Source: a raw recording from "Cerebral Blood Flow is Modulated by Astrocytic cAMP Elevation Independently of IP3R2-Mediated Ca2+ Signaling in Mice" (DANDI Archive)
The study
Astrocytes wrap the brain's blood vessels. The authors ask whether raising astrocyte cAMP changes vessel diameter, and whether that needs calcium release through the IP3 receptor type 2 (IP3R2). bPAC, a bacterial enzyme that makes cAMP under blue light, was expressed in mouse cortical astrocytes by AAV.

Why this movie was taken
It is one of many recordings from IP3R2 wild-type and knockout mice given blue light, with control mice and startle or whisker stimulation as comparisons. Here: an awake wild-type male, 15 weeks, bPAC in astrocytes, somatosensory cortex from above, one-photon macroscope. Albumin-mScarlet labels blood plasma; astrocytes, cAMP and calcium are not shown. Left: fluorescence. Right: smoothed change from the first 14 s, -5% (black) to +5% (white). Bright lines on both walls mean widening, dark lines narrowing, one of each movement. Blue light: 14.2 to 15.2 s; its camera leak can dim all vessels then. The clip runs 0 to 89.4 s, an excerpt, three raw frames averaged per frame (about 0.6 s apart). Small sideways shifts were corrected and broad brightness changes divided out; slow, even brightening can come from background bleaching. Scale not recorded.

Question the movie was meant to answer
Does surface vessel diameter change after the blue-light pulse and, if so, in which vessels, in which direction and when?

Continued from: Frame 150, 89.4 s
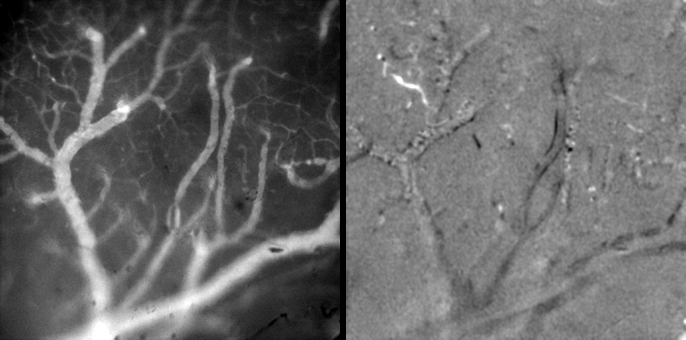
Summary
Smooth muscle actively sets the diameter of pial arterioles, while venules change mostly passively. Astrocytes could influence tone through endfeet or released signals, but neither they nor their cAMP is visible here. One connected path, the central vessel with its side branch and, more slowly, the trunk, changes calibre from the start. Before the light its upper part narrowed by about 7% at 3.0 s, swelled by up to 9% (4.2 to 7.8 s), narrowed by about 9% at 10.8 s and widened again at 12.0 s. After the pulse it widened by about 6% until 17.4 s, then narrowed at 18.6 and 21.0 s. Further narrowings of about 7 to 14% included 28.8, 30.6, 40.2, 48.6 to 50.4, 52.8, 63.0, 70.8, 73.2, 81.6 and 87.0 s, separated by recovery or slight widening. Dips came about every two seconds, and swings were of similar size, before and after the light. The large tree and slender neighbour showed mainly displacement and a slow 1 to 2% drift. In awake mice arterioles fluctuate while venules hardly do (PMC12096159), so the path is probably arterial and the tapering tree venous. Reopening within 0.6 s is fast for muscle relaxation alone and remains unexplained. Swings continued to the end at 89.4 s.

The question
Partly. Surface vessels do change diameter after the light, but the movie does not show that astrocyte cAMP causes this. The central vessel and side branch, with the trunk partly joining, narrow repeatedly from about 4 s after light onset (18.6 s), each time reopening within a few seconds. By 64.2 s the central vessel is at rest or slightly wider, and dips follow again, so no sustained constriction or dilation is seen. The dips reach lower than in the baseline because the average calibre is lower, not because the swings grew: the central vessel's upper part averages about 4% and the trunk about 2% narrower than in the 14 s baseline. That baseline includes a large swell, the trunk was already 4 to 5% narrow just before the pulse, and quiet vessels drift by 1 to 2%. A small tonic constriction is therefore possible but unproven. Possible arousal and a single trial also prevent attribution. IP3R2 dependence cannot be tested without comparing knockouts.

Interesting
1. The central path swings while close neighbours stay comparatively quiet. Selective calibre change is fairly certain; an arteriolar origin is probable. In a second recording of the same mouse, an even-calibre vessel crossing a venous-looking tree also varies before and after the light while the tree does not. Faster imaging with a smooth-muscle marker, flow direction, pulse, breathing and body movement would show whether tone, pressure or both drive the fast part.

2. A capillary segment beside the large tree brightens at 76.8 s, builds until about 83 s and remains bright at 89.4 s. A local change lasting at least 12 s is clear; plasma replacing red cells, through rerouted or stalled flow, is probable. Labelled red cells and line scans could test this, with longer recordings showing whether it reverses. A link to the light is speculative at this delay.

3. The trunk follows the central path's slow changes better than its fast ones, and often along one margin. It may be the parent artery, with its branch adding local changes, but displacement or unequal compliance is also possible; confidence is low to moderate. Depth-resolved two-photon imaging with arterial labelling could distinguish these.

